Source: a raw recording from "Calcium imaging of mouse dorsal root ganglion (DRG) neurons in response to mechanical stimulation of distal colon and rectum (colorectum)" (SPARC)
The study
The authors image dorsal root ganglia (DRG, T12 to S1) removed from mice with the colorectum and nerves still attached, at 32–34°C. They apply distension, mucosal shearing and chemicals to the colorectum to characterise its sensory neurons and where they lie.

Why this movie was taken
It is one of many recordings made to test individual neurons; nobody chose it for what it shows. It is an L6 ganglion of mouse 20200917 (saline group), marked Lyr1 (probably a focal layer). VGLUT2 neurons express GCaMP6f (brighter when calcium rises). The file name indicates graded colorectal distension, 15 to 60 mmHg; step times are not recorded. Only a small share of the neurons serve the colon. Left: widefield fluorescence, reduced in size. Right: the same field aligned, each spot's rise over baseline relative to its surroundings (black none, white 7%), lightly smoothed; it hides field-wide changes, and movement, focus shifts or debris can light it up. One frame in 7 of 1225 is kept (175), so brief events can be missed. Complete recordings last about 30–35 s; there is no clock or known scale.

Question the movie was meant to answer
Do any neurons in this ganglion change their calcium signal during colorectal distension, and if so which and when?

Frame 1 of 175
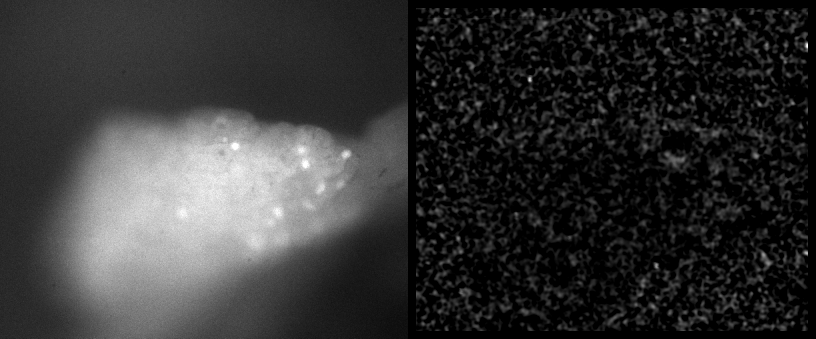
The L6 ganglion holds the cell bodies of sensory neurons, each sending one axon branch out to the periphery and another into the spinal cord. A minority of them serve the colorectum. When the gut wall is stretched, mechanically gated channels in those endings depolarise the axon. If spikes reach and invade the soma, voltage-gated calcium channels open and GCaMP6f in the VGLUT2 neurons brightens within a fraction of a second, then dims as calcium is cleared. Graded distension therefore asks which somata are wired to stretch-sensitive endings, and whether they fire at low pressure or only at pressures approaching the noxious range.

At the start the ganglion looks quiet. About a dozen somata stand out, mostly toward the tapered end where the tissue narrows into what is probably a nerve or root. Their steady brightness need not mean firing: it could reflect high GCaMP expression, raised resting calcium, poor cell health or simply being in focus. Dimmer neurons lie among them, and the broad glow elsewhere is probably out-of-focus ganglion. The rise map shows only speckle, as strong outside the tissue as within it, and a faint patch among the somata that has no clear cell shape. No neuron can yet be called responsive.

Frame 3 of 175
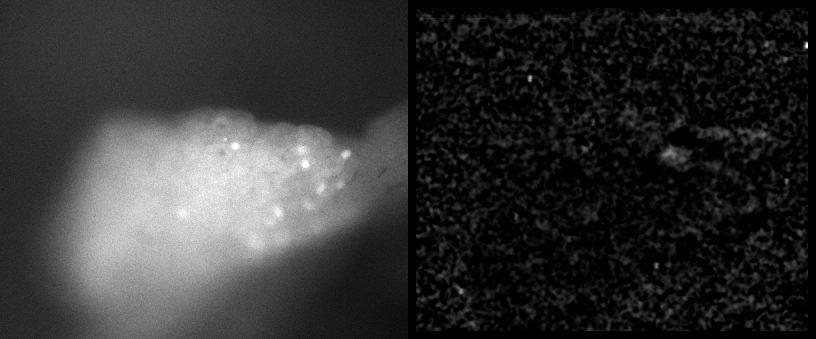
The ganglion has still given no clear response. In this interval, probably about 0.4 s if the recording is complete, the standout somata keep their brightness, so none shows the fast calcium rise expected when a spike train invades the cell body.

The faint patch noted earlier weakened and then came back stronger. It lies in dim tissue between the bright somata near the upper margin and is several times wider than any of them. A VGLUT2 neuron below the focal plane could look like this if its calcium were starting to climb, because tissue scatter spreads its light. Slight tissue movement or a focus shift explains it at least as well: a darkened area sits right beside the patch, and a faint band follows the ganglion's upper edge, a pairing that displaced tissue produces. A firing neuron should keep rising in one place and then decay, so the patch is only a candidate.

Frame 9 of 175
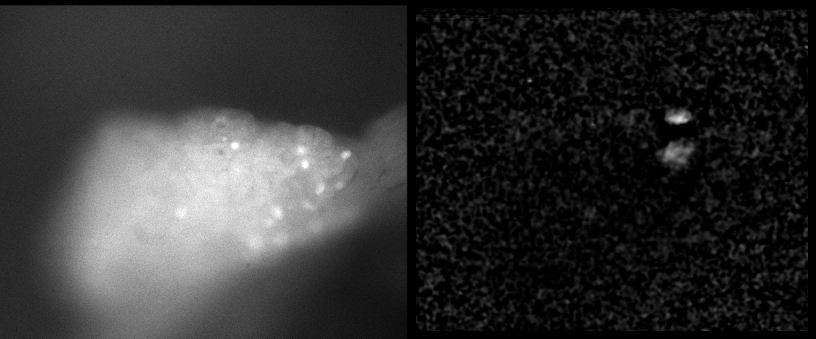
The ganglion is being pulled a short way as a whole, probably by the first distension step, and no neuron is clearly firing. In the last two kept frames it shifts by nearly half a soma diameter toward its notched upper margin. Two other layers of this ganglion, recorded in separate runs, jump at the same moment, so the pull is timed to the programmed stimulus; stretch of the gut transmitted along the attached nerve is the likely route. The pressure itself is not recorded.

Before the jump, the candidate patch faded almost to nothing and returned. It strengthened as the jump began, alongside a second, brighter patch at the upper margin with a dark band between them. The pair sits at the notch between two bulges of the ganglion's edge, where displaced tissue would leave gain beside loss. A firing soma should keep a single fixed focus that rises quickly and decays smoothly. The lone soma in the hazy region also moves slightly relative to the others, so the tissue deforms as well as shifts. This weakens my idea of a deep neuron, and none of the standout somata brightens clearly.

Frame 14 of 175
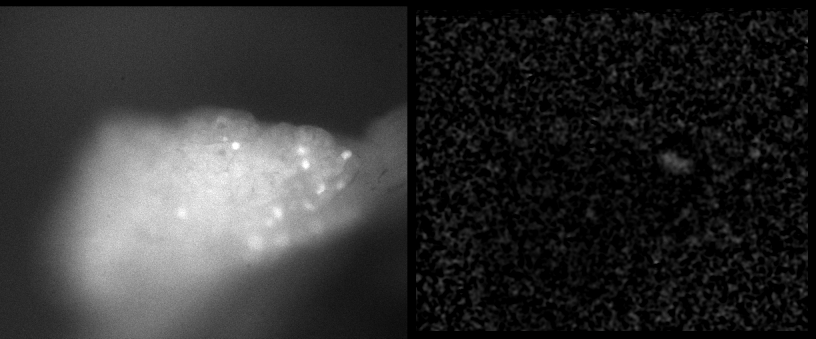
The ganglion stays held in its displaced position, as it would during a sustained distension step, and its neurons still give no clear stretch response. Over about a second it shows no return toward its starting place. Only the local pattern at the notch changes: the patch at the upper margin vanished first, so it belonged mainly to the moment of the pull. The dark band lasted longer, and the inner patch kept its brightness for most of this time before dimming while sliding slightly away from the margin. Calcium clearance in a soma would dim a focus in place, without drift or a neighbouring deficit, so this sequence strengthens the case for moving tissue. Something semi-opaque drifting over the ganglion could leave a similar pattern.

The standout somata keep their brightness. The bright soma at the tapered end coincides with a faint spot in the rise map, barely above the speckle. A neuron this bright and sharp-edged gives such a spot when it shifts even slightly, so only a sustained climb there would suggest firing.

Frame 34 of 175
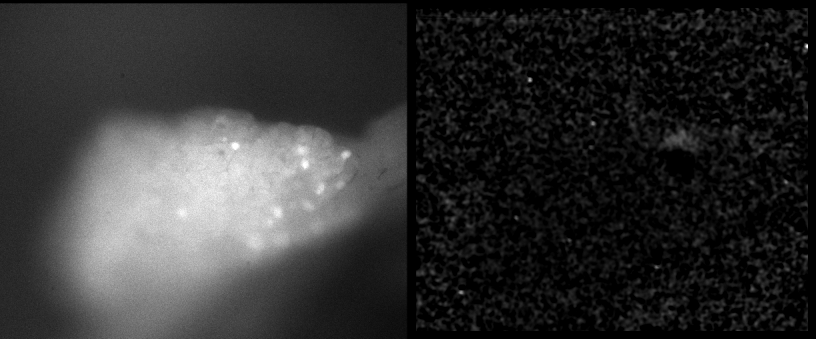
The ganglion is released from its first displacement at the end of this interval, and no neuron has given a convincing calcium response to it. It is held in place for most of these roughly four seconds, then slips about halfway back in the last two or three kept frames. The hold lasts 25 kept frames in all, and the laboratory's published protocol uses 5 s pressure steps (PMC6513768), so this was probably the first step, with kept frames about 0.2 s apart.

During the hold the disturbance beneath the notch is rhythmic. The inner patch brightens about every four kept frames, near 0.8 s if sampling hides nothing faster, and the tissue nearer the upper margin brightens in between. A neuron could fire rhythmically, but it would not hand its signal to the tissue beside it on every beat. A pulsing bath flow moving a loose piece of tissue, or something semi-opaque over it, is a likelier cause. With the release the inner area becomes a deficit and the tissue nearer the margin brightens.

The bright soma at the tapered end shows only a weak, flickering rise. The pinpoint specks are far smaller than somata and some lie outside the ganglion, so they are probably sensor artefacts.

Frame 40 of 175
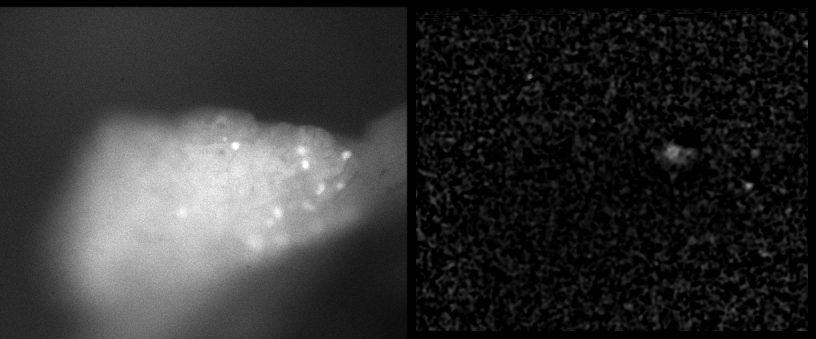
One small neuron in the tapered end may be starting to fire just as a second displacement begins, probably the second distension step. In the current frame a compact, soma-sized rise of nearly 5% appears where the left view shows a distinct cell body, close to the nerve-side margin. Unlike the patch beneath the upper margin it matches a real soma and has no obvious dark partner. A brief volley as the gut wall is stretched would look like this, and GCaMP6f in this preparation can resolve single spikes (PMC6513768).

One frame is not enough, however. The whole ganglion jumps toward its notched margin in this same frame, again in step with the other layers' recordings. This soma has also pulsed weakly, by about 2%, at the same rhythm of roughly 0.8 s as the disturbance beneath the notch, which reverses now too. A small bright cell riding on moving tissue could therefore be lit by the jump. A fixed rise that outlasts the next pulses, then decays smoothly, would favour calcium. The other standout somata show no clear rise.

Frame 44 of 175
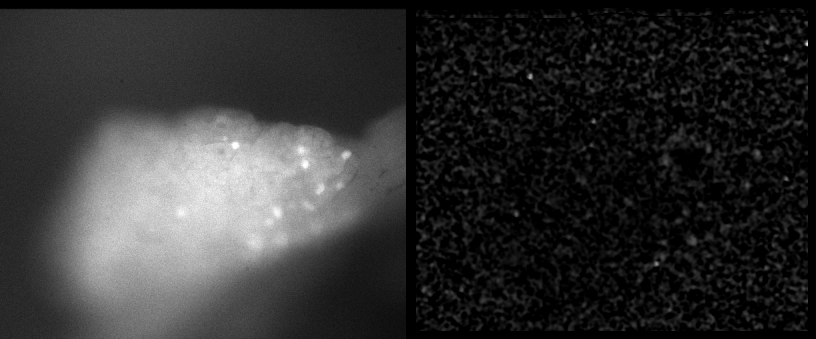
The small neuron near the nerve-side margin does not sustain its rise, so my suggestion that it had begun to fire is now weaker. Its spot halved in the next kept frame and was gone within about 0.4 s, although the ganglion stays displaced; at the end it shows only another weak pulse. One or two spikes at the onset of stretch could give a transient this brief, but so could the jump itself acting on a cell that already flickers. The neighbouring patch dimmed almost as fast and again became a deficit.

A weak soma-sized rise lies over one of the blurred cell bodies along the opposite margin, and it persists. It came up with the displacement. The same cell was weakly raised during the first displacement and fell when that was released, so it follows the stimulus in a way a slowly adapting stretch-sensitive neuron would. A blurred soma on the tissue edge would also brighten for as long as the ganglion is tilted or shifted, so it needs a time course of its own before it counts as a response.

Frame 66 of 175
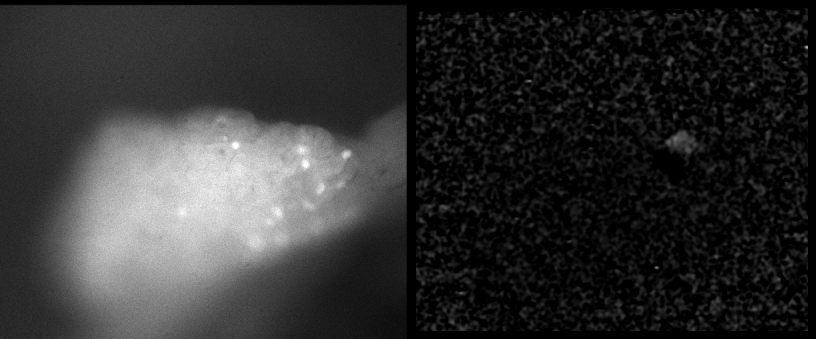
The ganglion is released from its second displacement at the end of this interval, and no neuron gives a convincing stretch response over these roughly four seconds. The displacement lasts about 25 kept frames, like the first, which fits a second 5 s pressure step. The weak rise over the blurred soma on the margin opposite the notch lasted as long as the displacement. It fluctuated without a steady climb, formed part of a faint band along that margin toward the nerve, and fell within two or three kept frames of the release. Its timing alone could suit a neuron firing through the step. A spiking neuron brightens within its own outline, however, whereas a band along the tissue edge is what a sustained shift or tilt would leave.

Beneath the notch, the patch kept pulsing against its deficit about every four kept frames. The release then left the tissue nearer the margin at its brightest of this interval, beside a deep deficit, the same arrangement that followed the first release. A deep neuron remains possible but is not needed to explain this. The small nerve-side neuron shows no second strong flash, and the standout somata stay steady.

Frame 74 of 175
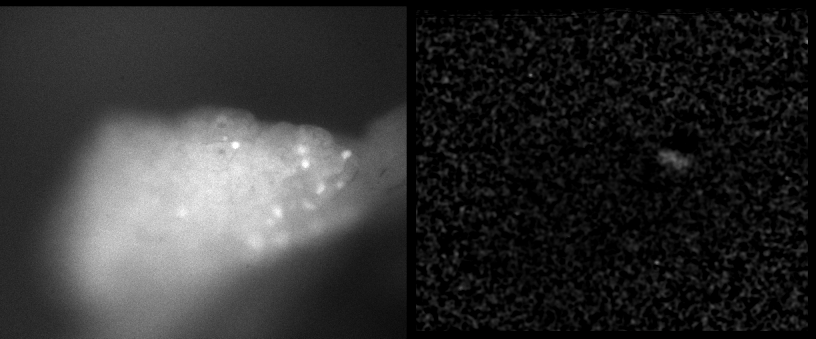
The ganglion rests briefly between displacements and then moves again in the last two kept frames, probably with a third distension step; no neuron shows a convincing stretch response. The pause since the second release is about eight kept frames, the same as the earlier pause, and the new shift is smaller, about a quarter of a soma diameter. The small size does not reveal the pressure, because the pull on the ganglion depends on how the gut and nerve move.

During the pause, the patch nearest the upper margin and the deficit beneath it faded, weakly swapped sides and returned. As the new shift begins they exchange places completely: the former deficit is now the bright patch. Calcium in a firing soma should rise in one place and clear over time, so these exchanges argue further for displaced tissue or something semi-opaque moving over it. A thin, faint rise along the ganglion's upper edge toward the nerve also appeared in mid-pause and then disappeared, again fitting a shifted edge better than a cell.

No distinct soma lies under the current patch. The small nerve-side neuron and the standout somata stay steady apart from that cell's weak pulsing.

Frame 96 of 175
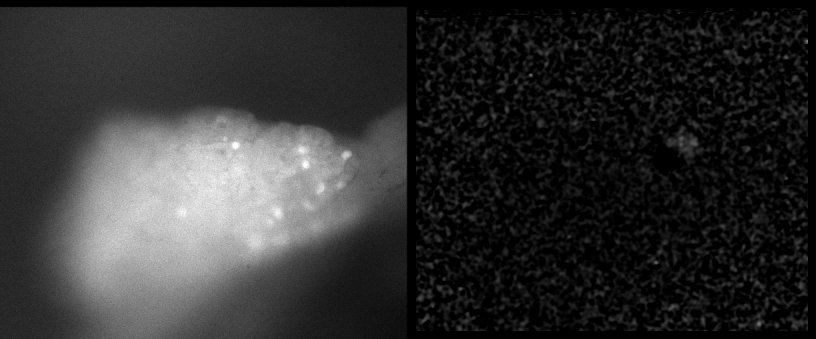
The L6 neurons still show no convincing calcium response over these roughly four seconds, while the ganglion stays in its third, small displacement. The blurred soma on the margin opposite the notch brightens by under 1% this time, against about 2% in each earlier displacement. Its rise therefore follows how far the ganglion moved. If pressure is stepping upward, as the protocol's name implies, a stretch-sensitive neuron should respond at least as strongly as before, so this argues that its signal is movement.

Beneath the notch the disturbance is rhythmic and local. The inner patch brightens about every 0.8 s, the tissue just nearer the margin brightens in between, and by the end the inner area is a deficit. I described the ganglion as rocking, but the sharp, bright somata nearby would show even slight residual motion first, and they stay steady. Alignment would remove only movement shared by the whole field, so a small piece of tissue pulsing in the bath flow, or something semi-opaque over it, fits better. The rhythm does not keep time between separate recordings of this ganglion, so it is not driven by the pressure steps. A weak signal from a deep neuron could still be hidden beneath it.

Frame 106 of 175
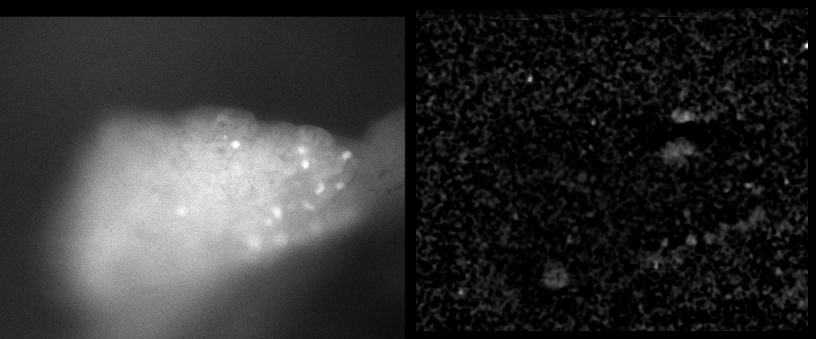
One out-of-focus neuron in the broad, hazy part of the ganglion may be starting to fire, the best candidate so far. A faint rise emerges there at about the moment the third displacement is released, stays in one place and strengthens over a little more than a second, reaching between 1.5 and 2% over its surroundings. It is about two soma diameters wide, as scatter would make a deep cell. It has no dark partner and ignores the pulsing beneath the notch. Gradual calcium build-up during repeated spiking would look like this. No distinct cell body is visible there, so local tissue movement or a focus change remains possible. Because it grows during the pause, it is not a simple response to the onset of stretch.

In the last frame the ganglion jumps by more than a soma diameter, the largest displacement yet and probably the fourth distension step. Spots light up at once along the margin opposite the notch, which is probably movement. The small nerve-side neuron flashes by about 5% in this same frame, as it did when the second displacement began. A brief stretch-onset volley could explain that repeat, but the flash again coincides exactly with the jump and with one of that cell's rhythmic pulses.

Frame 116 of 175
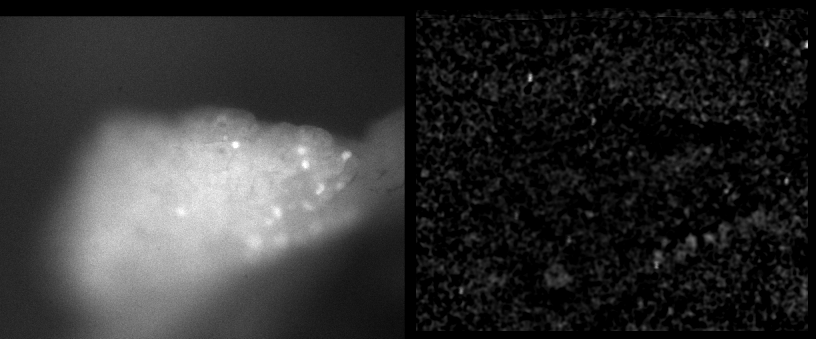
The ganglion is held in its largest displacement, probably by the fourth distension step, and the hazy-region neuron remains the most plausible calcium candidate. Over these roughly two seconds the rises along the margin opposite the notch persist and merge toward a band, while a deficit lengthens along the upper edge toward the nerve. Gain on one edge with loss on the other fits a small tilt or residual shift. The spots do overlap blurred somata. One of them gains about 3.5%, in proportion to the larger displacement, and their simultaneous appearance in a single frame argues against independent firing.

The disturbance near the notch lost its outer patch first. Its inner patch then pulsed three times, about 0.8 s apart, each pulse weaker than the one before by the end.

The hazy-region rise peaks just after the jump, then dims in place by about a quarter and is still present. So it fades while the stretch presumably continues. Slow calcium clearance or falling spike rate after a firing bout would look like this, but a focus change would too, with no distinct soma visible there. The small nerve-side flash lasted a single kept frame, and the standout somata stay steady.

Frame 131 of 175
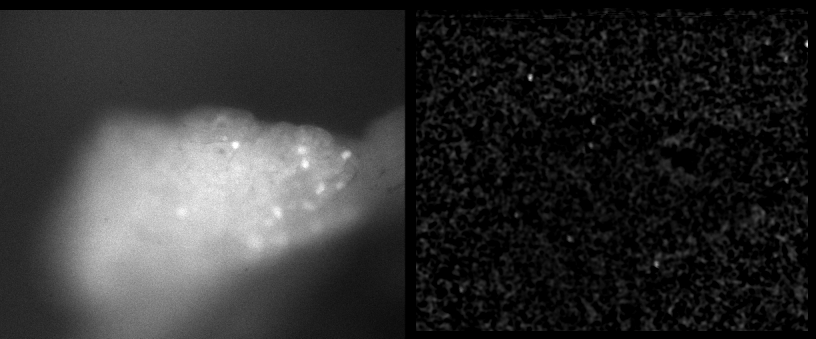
The ganglion is held displaced until the last frame or two and then springs back, which fits the end of a fourth 5 s distension step. The rises along the margin opposite the notch persist for about 25 kept frames in all. They then drop sharply within about 0.4 s, along with the long deficit on the upper edge, as the ganglion moves back about half the distance. Calcium in separate somata would clear gradually and at different rates; a shared, abrupt end points to tissue returning. Because other layers of this ganglion were displaced and released at the same times in separate runs, the pull probably comes from the gut.

The hazy-region rise follows a different course. It loses about half its strength within roughly a second, well before the release. A faint remainder then lingers and disappears only with the release. The main fade and the earlier start are therefore not explained by this displacement, but the weak tail may be. A prolonged calcium rise in a deep neuron stays plausible, though it is single, weak and without a visible soma.

Beneath the notch, the patch and deficit keep exchanging places, more weakly than before. The standout somata stay steady.

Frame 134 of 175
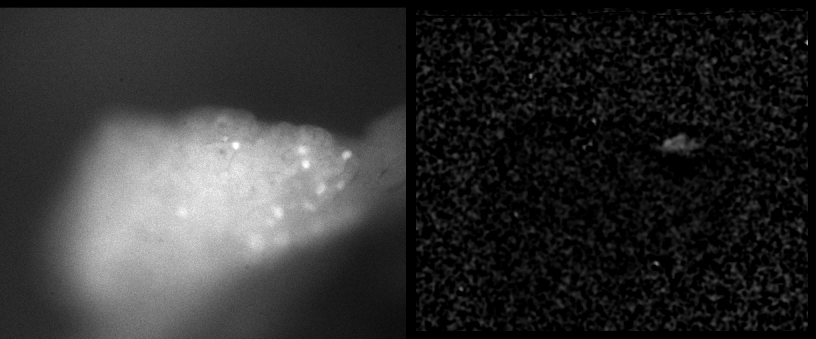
The ganglion is still easing back after the fourth displacement, and no neuron gives a convincing response. Over about half a second, the tissue nearer the upper margin beneath the notch brightens steeply in two kept frames and then levels off, while the deficit just beneath it broadens and then narrows.

A spike train could brighten GCaMP6f this fast, but calcium entry would not dim the tissue alongside. The same arrangement, bright nearer the margin and dark beneath, also followed the earlier releases. So the disturbance is not wholly independent of the larger displacement: its resting arrangement seems to depend on where the ganglion sits, with the faster pulsing superimposed. A small piece of tissue that lags or folds as the ganglion moves, or something semi-opaque above it, fits this better than a neuron.

The hazy-region rise is lost in the speckle and does not return here, so that possible transient remains a single weak event. No neuron brightens as the stretch presumably ends, and the standout somata stay steady.

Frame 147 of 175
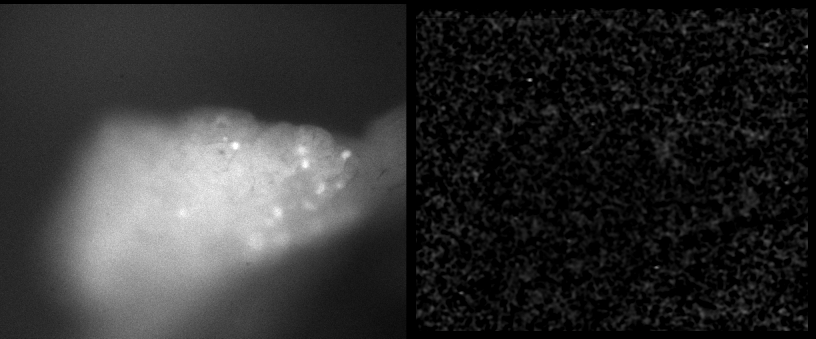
The ganglion drifts slowly back toward the position it held before the first displacement, and no neuron gives a convincing calcium response over these roughly two and a half seconds. This is gradual settling, as stretched tissue shows after a load is removed, with no new jump. By the end, a faint deficit lies along the margin opposite the notch and weak rises appear along the upper edge, as at the start of the movie. That pattern is the reverse of the displaced state and probably marks the rest position. A faint, diffuse rise just inside the opposite margin belongs to the same moment and needs to persist in one soma before it suggests firing.

Beneath the notch, the bright patch nearer the margin and its deficit hold for about two seconds with two dips, then collapse within about 0.4 s. The regular pulsing is weaker than before. Calcium clearing from a neuron would not erase a neighbouring deficit in step with it, so a local mechanical or optical disturbance still fits best. The hazy-region rise stays absent, and the standout somata stay steady.

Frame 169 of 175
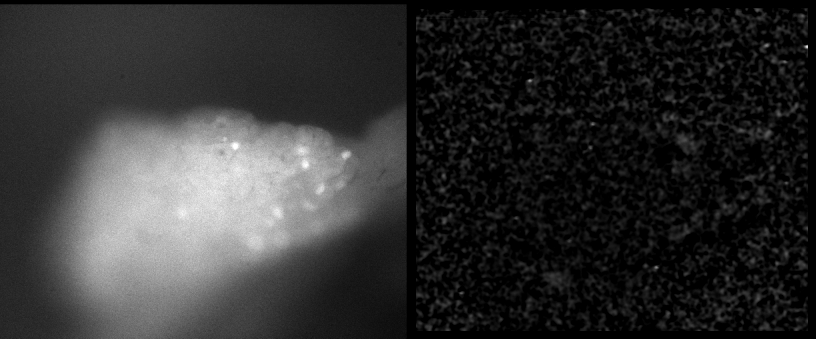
One deep neuron in the hazy part of the ganglion may be starting to fire again, this time with the ganglion at rest. A faint, broad rise with no dark partner has climbed there over about the last second, at the same spot and of the same width as the rise that began near the third release. Recurrence at one fixed place favours a single cell over chance speckle. The ganglion shows no jump now or in the roughly seven seconds since the last release, so displacement does not explain it and neither does a stretch onset. A local focus change is still possible, no distinct soma is visible, and it would need to persist.

The tapered end otherwise stays near its rest position, with weak rises along the upper edge and, in several frames, a faint deficit along the opposite margin. The diffuse rise just inside that margin fades into the speckle, so it gives no sign of sustained firing.

Beneath the notch, the inner patch pulses again about every 0.8 s for most of these roughly four seconds, trading with the tissue nearer the margin. Within the last second the patch moves to the margin side. The standout somata stay steady.

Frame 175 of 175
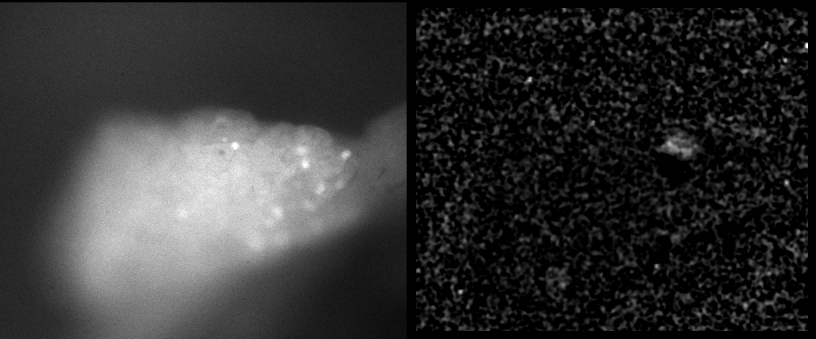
One deep neuron in the hazy part of the ganglion remains a possible calcium responder as the recording ends. Its faint rise meets the test of persistence: it climbs a little further, then holds, in place and with no dark partner, for just over a second, while the disturbance beneath the notch weakens and recovers. It lies where the earlier hazy-region rise lay, so the two are probably repeated activity of one cell about 13 s apart. Sustained low-rate firing could hold calcium up this way, with scatter spreading the light. However, no distinct soma lies under it and the movie stops before any decay, so a local focus change is still possible. It comes long after the last displacement, which makes a direct response to stretch unlikely.

Beneath the notch, the patch and deficit dip for a frame or two, then strengthen together, again fitting a local mechanical or optical source. The last frame's speckle is stronger everywhere, so its extra brightness there means little.

The standout somata stay steady throughout. This ganglion therefore offers one weak, deep candidate whose activity does not follow the four displacements, and none of its neurons can be called distension-sensitive.

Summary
The L6 ganglion holds sensory neuron somata, a minority of which serve the colorectum. Stretch-evoked spikes that reach a VGLUT2 soma should open calcium channels and brighten GCaMP6f, which then dims as calcium clears.

The ganglion is displaced four times, at frames 8–33, 40–65, 73–98 and 106–131: 25 kept frames each, with pauses of about 8. Two other layers of this ganglion, recorded separately, move at the same frames. The laboratory's published protocol uses computer-controlled steps of 15, 30, 45 and 60 mmHg, 5 s each (PMC6513768), so these are probably the four steps, at about 0.2 s per kept frame (roughly 1.5–6.5, 8–13, 14.5–19.5 and 21–26 s). The fourth moves the ganglion by more than a soma diameter.

The standout somata stay steady. Somata along the margin opposite the notch brighten during displacements, in proportion to the movement. Beneath the notch, a patch and a deficit exchange places about every 0.8 s. One small nerve-side soma flashes at two displacement onsets. One spot in the hazy region rises from about 19.5 s, peaks near 21 s and mostly fades by 24 s, then rises again from about 33 s to the end.

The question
No resolved neuron shows a convincing distension response, and the movie does not show that the ganglion lacks responders. With the steps placed by the displacements, three signals can be judged.

The margin somata rise and fall with each displacement (frames 44, 66, 116, 131). Their gains of about 2, 2, 0.8 and 3.5% follow the distance moved, and they end abruptly together, so movement explains them better than calcium.

The nerve-side soma brightens by about 5% at frames 40 and 106, the first frames of displacements two and four, for one or two frames. A brief onset response is possible, but the cell also flickers with the notch rhythm and the flashes coincide with the jumps.

The hazy-region spot (frames 106–116 and 169–175) is the best calcium candidate, reaching nearly 2%. It does not follow the steps: it grows after the third release, fades during the fourth step and returns about 7 s after the last. In another mouse's L6 ganglion, by contrast, bright cells rise and fall in repeated blocks with about this step spacing. The actual pressures are not recorded. Brief, field-wide or out-of-focus responses could be missed, and two of the brightest somata are saturated in the left view, so their steadiness rests on the rise map.

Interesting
1. One deep cell may be active twice, about 13 s apart, without following distension. It could be a spontaneously active neuron, or one serving another organ. Confidence is low to moderate: the place repeats, but no soma is visible and focus changes could look similar. Refocusing there, or two-photon imaging with and without distension, would test it.

2. The notch disturbance is rhythmic and local, and its beat does not keep time between separate recordings of this ganglion, so the steps do not drive it. A pulsing bath flow moving loose tissue or debris is the likeliest cause, and a contracting vessel is less likely. I am fairly confident that it is not mainly neuronal calcium. Stopping the flow, adding a calcium-insensitive second fluorophore and sampling every frame would separate these.

3. Stimulus-locked movement can imitate a slowly adapting stretch response, with somata on the tissue edge brightening for exactly the length of a step. A second, calcium-insensitive fluorophore in the same cells, or cutting the nerve's mechanical pull while leaving conduction intact, would show whether any of that signal is calcium.

